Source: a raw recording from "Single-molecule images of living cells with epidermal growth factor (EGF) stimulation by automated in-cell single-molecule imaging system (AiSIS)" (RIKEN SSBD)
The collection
One short movie per well from the inner 60 wells of a 96-well plate, apparently imaged in sequence on one day; 33 wells are available. In the group's paper, serum-starved CHO-K1 (Chinese hamster ovary) cells were found, focused and imaged automatically, and a robot added EGF (up to 60 nM) or mock solution. There is no plate map, so wells are not known to be replicates.

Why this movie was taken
It is the field from well D7. Grey is GFP-tagged human EGF receptor in the basal plasma membrane, by TIRF with 488 nm light. A spot may be one receptor, a cluster or unresolved neighbours. Single panel, 512 x 512 pixels, 0.072 µm per pixel (37 µm across); 100 consecutive frames, 33 ms apart, 0 to 3.3 s. EGF dose or mock, and time since addition, are unknown; no addition is recorded during the movie. Scaled to 8 bits (brightest spots may be clipped; brightness not comparable between movies), lightly smoothed, fixed contrast, no time binning or bleaching correction.

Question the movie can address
How are the EGFR-GFP spots distributed, and do their position, number or brightness change over 3.3 s?

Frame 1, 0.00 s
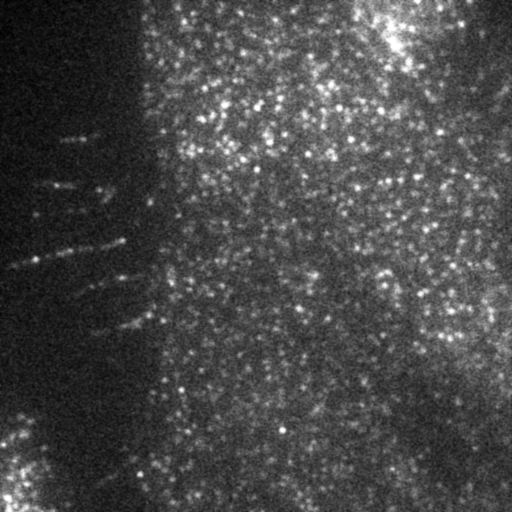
The basal membrane of a cell, probably CHO-K1, carries human EGFR-GFP, a receptor tyrosine kinase that spans the membrane. CHO cells have little or no EGFR of their own, so signalling would depend mostly on this introduced receptor. In other work, unliganded EGFR diffuses as monomers and some preformed dimers; EGF stabilises active dimers, which phosphorylate each other's tails, recruit adaptors such as Grb2, slow down, cluster and enter clathrin-coated pits. This film tests only whether receptors move, gather or dim over 3.3 s, in a cell whose EGF exposure is unknown.

At the start, receptors are spread across the adherent membrane as hundreds of discrete spots over a diffuse haze, probably unresolved or fast-moving receptors plus some out-of-focus light. The spots vary widely in brightness, so the brightest probably hold several receptors, perhaps clusters or coated pits, though near neighbours could merge. Spots are denser and brighter in the upper part of the cell, and one intense patch there could be closer adhesion, folded membrane or internal receptor. Thin receptor-bearing processes lie beyond the cell's edge, either filopodia or retraction fibres, and part of another cell lies nearby. One frame cannot show mobility or whether the receptors are activated.

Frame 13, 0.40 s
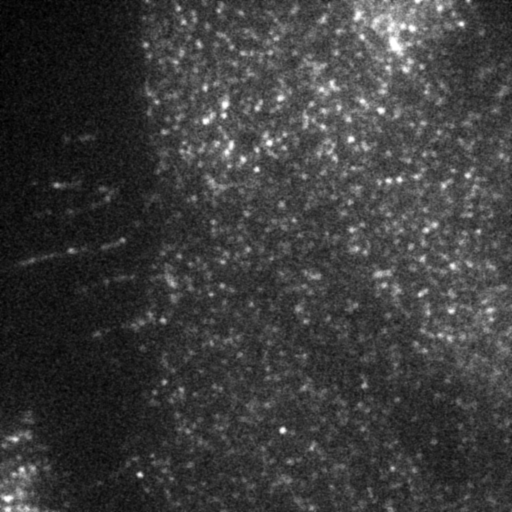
The receptor population splits into two behaviours. Most of the brightest spots stay put: about four in five of the brightest hundred outside the intense patch still have a spot within 0.1 µm of their starting place at 0.4 s, including a short row on the right side of the cell and isolated spots in the dim lower region. These receptors are probably confined in clusters, coated pits or adhesion-linked membrane, although a very bright, steady spot could also be material stuck to the glass. About half of the next few hundred, fainter spots cannot be matched between the two times. That fits receptors diffusing freely: at about 0.1 µm²/s, measured for EGFR-GFP in resting CHO cells (PMC6650801), one would travel roughly 0.4 µm in this time, though blinking and bleaching would also break the match.

Along the longest process, the outermost bead of receptor weakens, while the middle one and the one nearest the cell stay within about 0.3 µm of where they were. Receptors there are probably held loosely at favoured sites, such as swellings or adhesions of the thin membrane tube.

Spots and haze also dim gradually across the cell, with no visible gathering into new clusters. Photobleaching is the likeliest cause, since endocytosis normally takes tens of seconds to minutes.

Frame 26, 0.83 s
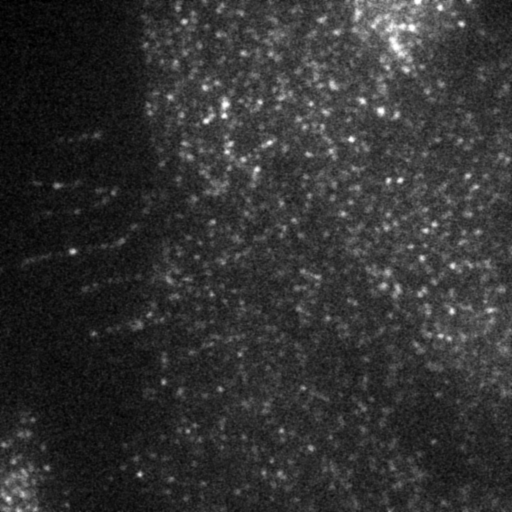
The confined receptors keep their places for another 0.4 s while the mobile ones keep reshuffling. A close pair from the row on the right, and several bright spots in the dense upper region, hold position throughout, while the outer members of that row fade where they stand. That puts confinement near a second or longer, much more than free diffusion would allow, and fits receptors trapped in clusters or coated pits.

The brightest isolated spot in the dim lower region loses about 40% of its signal without moving. It drops by 0.57 s, partly recovers at about 0.63 s and drops again from 0.70 s, while another isolated spot near the cell edge stays bright. This loss is faster than the general dimming. Probably some of the GFPs in the spot bleached or blinked; a vesicle leaving the evanescent field is possible, but nothing here shows inward movement. The fading makes permanently bright debris unlikely for this spot.

The haze and fainter spots thin out further, and no lasting new clusters form. Sites holding several receptors should outlast single ones as GFP bleaches, so the stable fraction will look increasingly prominent without any new clustering.

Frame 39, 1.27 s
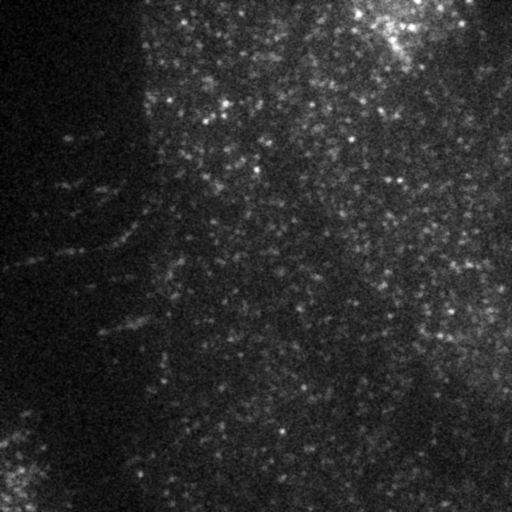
The confined sites prove longer-lived than the fluorescence reporting them. In the upper part of the cell, one isolated receptor spot weakens from about 0.97 s and loses more than half of its signal at 1.07-1.10 s, then returns by 1.13 s at the same place and stays bright. GFP blinking in a trapped receptor or small cluster probably explains this, although a receptor leaving and another binding at the same site is possible. Lost signal therefore need not mean that a receptor has left.

A compact group and a nearby spot in this region also hold position, the latter becoming rounder and brighter as the signal beside it disperses. That could be receptor capture, but recovery from blinking would look the same. One member of the close pair on the right dims while its neighbour persists, as expected if each spot bleaches independently.

Along the longest process, the bright mid-length bead gives way to a more spread-out signal centred on the same site, as if receptors loosen from it locally. In the lower process, the outermost bead appears about 0.5 µm nearer the cell from 1.00 s. Two beads are visible just before this, so either receptors diffused along the tube or a neighbouring group took over. Overall dimming continues, without sustained gathering across the cell.

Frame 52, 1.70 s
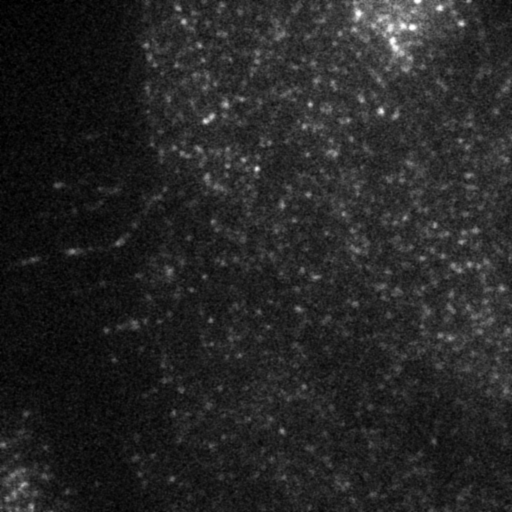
Several confined sites dim sharply without moving, as expected when a trapped site contains only a few fluorescent GFPs. The isolated spot in the middle of the upper region loses more than half of its signal between 1.30 and 1.40 s and then stays faint in place. In the close pair on the right, one member drops between about 1.40 and 1.50 s and the other, already weakening, at about 1.57-1.63 s, so they fail one after the other. Bleaching or blinking is the likeliest explanation, though receptors could also have escaped and diffused away. Other sites, including the bright one below the compact group, persist, so loss is local to each site. Within the compact group, two neighbours stay close and partly merge optically while others fade, which does not establish receptor association.

Along the longest process, the spread-out signal becomes compact beads again, one near mid-length and another toward the cell. The mid-length bead re-forms within about 0.1 µm of where it sat at 0.83 s. That return fits receptors diffusing locally and being caught again at a favoured site better than steady transport. Overall dimming continues, and no lasting increase in clustering is visible.

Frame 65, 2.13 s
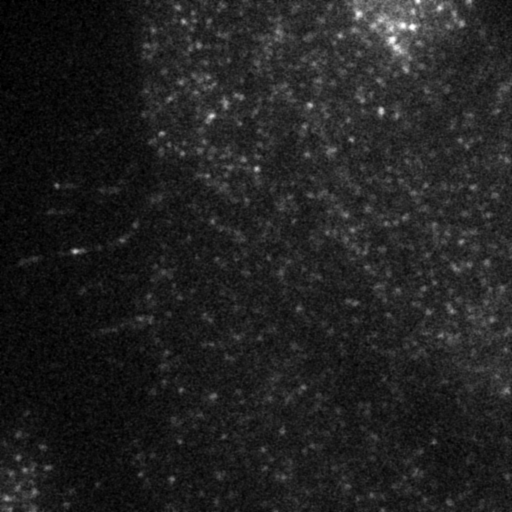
The confined sites mostly flicker rather than move. The bright receptor spot below the compact group weakens at about 1.80-1.93 s, then is strong again in place by 2.00 s. A spot in the middle of the upper region dips at 1.80-1.83 s and has recovered by 1.93 s, whereas the site that dimmed around 1.35 s, nearly 4 µm away, stays faint and flickers up only slightly near 2.1 s. The quick returns favour GFP blinking over permanent bleaching or escape, although another receptor could have entered the site. In the compact group's merged pair, one member fades from about 1.80 s while its neighbour still dominates at 2.13 s, as expected from independent emitters.

At the cell's edge, a receptor spot lights up at 1.83 s, stays put until 2.00 s and then weakens. This may be a mobile receptor pausing briefly, or a short overlap of neighbours, and it is too brief to count as stable clustering.

In the longest process, the mid-length bead is bright and compact again at 2.13 s, within about 0.3 µm of its earlier place, while the one nearer the cell is weaker, again without steady transport. Receptors show no sustained gathering, and overall dimming continues slowly.

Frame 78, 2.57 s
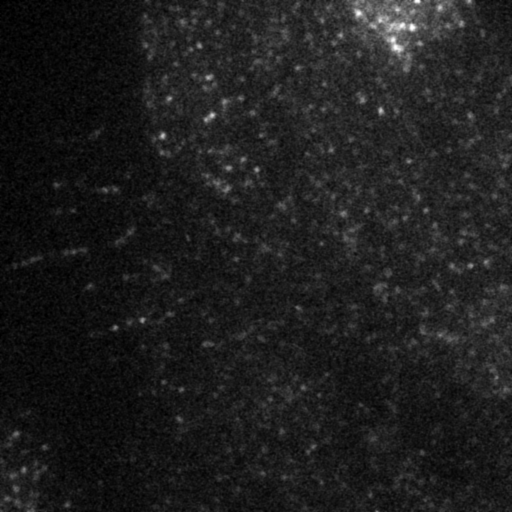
Receptors at confined sites keep switching brightness independently, while mobile receptors rearrange around them. The steady spot below the intense patch holds position throughout. The one below the compact group peaks at about 2.20-2.27 s, then weakens in place, and the spot in the middle of the upper region fades from about 2.43 s and is hard to find by 2.57 s. In the merged pair, both members are distinct again by 2.43 s, so the dimmed one was probably blinking, though a new receptor could have arrived. A site at the cell's edge brightens by 2.43 s and stays bright to 2.57 s, which could be blinking recovery or local capture.

In the longest process, the bright bead disperses by 2.20 s without the process moving. In the lower process, a diffuse streak becomes separate beads by about 2.50 s. Receptors are probably diffusing along both membrane tubes. The haze thins further, consistent with bleaching, and no cell-wide clustering appears.

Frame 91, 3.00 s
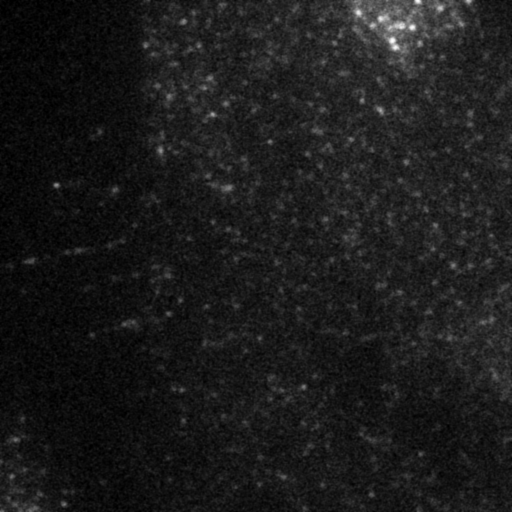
Confined EGFR sites keep their positions while their brightness varies independently. In the merged pair, both receptor spots stay distinguishable until 2.93 s, then one is nearly lost by 3.00 s while its partner remains. The compact trio nearby fades from about 2.80 s, and one member, the long-lived spot below the compact group, is lost in place by 3.00 s, yet an adjoining site strengthens. Such mixed gains and losses suggest bleaching and blinking, with some receptor exchange, rather than coordinated clustering or internalisation.

At the cell's edge, the bright site is dim by 2.73-2.77 s, recovers at 2.80-2.87 s and then fades again to a weak remnant by 3.00 s. A spot about 1.2 µm away brightens at 3.00 s, but weaker signal was already there, so this need not be the same receptor moving.

In the lower process, separate beads merge into a broader streak, while a bead in another process stays bright in place from 2.63 s. Receptors there probably range from mobile to locally trapped. No cell-wide gathering appears, so EGF activation remains unresolved.

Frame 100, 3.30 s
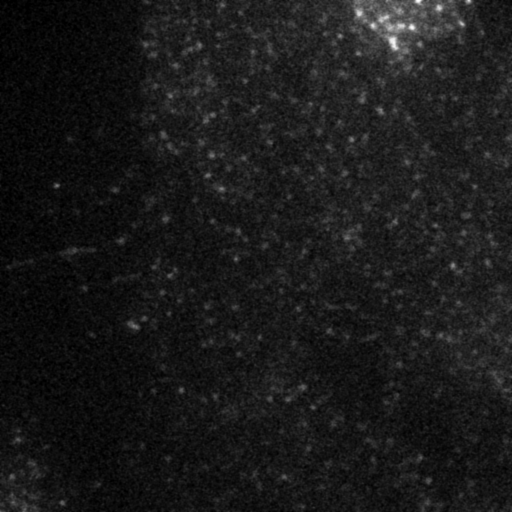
EGFR remains split between confined and mobile receptors to the end. One spot in the upper half of the cell keeps its place from 3.00 to 3.30 s, as does the steady one below the intense patch, probably in clusters or pits. In the merged pair, the member nearly lost at 3.00 s is visible again in place from 3.03 s, which fits blinking. The spot bright at the cell's edge at 3.00 s weakens by 3.07 s, lingers faintly until about 3.20 s and is then gone, which fits a brief stay or blinking.

Further inside, a bright streak fades, and a compact spot appears about 0.5 µm from its brightest point by 3.20 s. That offset suggests receptor movement or a different receptor rather than simple recovery. Nearby, one spot gives way to a close pair, which could be newly visible neighbours rather than a dimer separating.

Receptor beads in the longest process spread into a streak, while the lower process's streak becomes compact, again without steady transport.

Over 3.3 s, receptors move locally and GFP dims, but no sustained cell-wide clustering or clear internalisation appears. Without the dose or a phosphorylation reporter, EGF activation cannot be judged.

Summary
EGFR-GFP receptors in the basal membrane form two populations, one confined and one mobile. At 0 s, hundreds of receptor spots cover the membrane over a diffuse haze, densest in the upper part of the cell. Most of the brightest spots stay within about 0.1 µm (roughly four in five over the first 0.4 s, and about a third still matched at 3.27 s, against about 5% by chance), probably in clusters, coated pits or adhesion-linked membrane. About half of the fainter spots cannot be matched after 0.4 s, as expected for free diffusion, though blinking and bleaching contribute. Some sites hold position for the whole film, including one on the right side of the cell. Others dim sharply (about 1.3-1.6 s) or recover in place (1.13 and 2.00 s), so GFP blinking and bleaching probably set much of their visible lifetime. In the longest process, receptor beads spread and re-form around the same few sites from 0 to 3.3 s without steady transport, consistent with local diffusion and trapping along a membrane tube. Most of the cell dims progressively, by about two-thirds in all, which fits photobleaching better than endocytosis in so short a time. In other work EGF slows EGFR in CHO cells (PMC6650801) and makes ligand-bound receptors more confined (PMC10170156); neither its presence nor its effect can be read here.

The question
The movie answers partly. Distribution is clear: receptor spots are widespread but uneven, denser in the upper cell, with an intense patch and receptor-bearing processes (0 s). Position is answered in part: many bright spots stay fixed (0, 0.83, 1.70, 2.57 and 3.30 s), whereas many fainter ones cannot be matched, so their mobility is inferred rather than tracked. Visible number and brightness fall across most of the cell: at one fixed threshold, spots drop from about 890 at 0 s to 480 at 1.70 s and 260 at 3.30 s, although single sites recover. Bleaching hides any true change in receptor number. Neighbouring frames share some noise, so changes faster than about 0.07 s are blurred and single bleaching steps cannot be counted safely. No sustained cell-wide clustering or clear internalisation appears. EGF response cannot be tested without dose, timing or a matched mock control.

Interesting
1. The intense patch dims less than the membrane around it (about 40% against about 70%), and several discrete receptor sites inside it stay bright in fixed positions to 3.30 s. It could hold dense receptor clusters, folded membrane, or receptors deeper in the evanescent field where excitation and bleaching are weaker. The contrast is clear, but its cause and true size are uncertain because clipping hides early dimming. Unclipped intensities, a membrane dye and varied TIRF depth would test it.

2. A receptor bead in the process above the longest one stays within about 0.05 µm from 0 to 3.30 s. The longest process also keeps three favoured sites, but its mid-length bead wanders by a few tenths of a micrometre and repeatedly spreads and re-forms. Adhesions or membrane swellings may trap receptors tightly in one place and loosely in the other. I am fairly sure of the positions, but not that the same molecules stay. Photobleaching the beads and imaging integrin would test exchange and adhesion.

3. Short linear streaks or rows of receptors appear beneath the cell at 0.83, 2.57 and 3.30 s. Ventral membrane folds, cytoskeletal fences or fast movement might align them; chance alignment is possible, so confidence is low. Faster tracking with actin and membrane labels, compared with randomised spot positions, would test this.

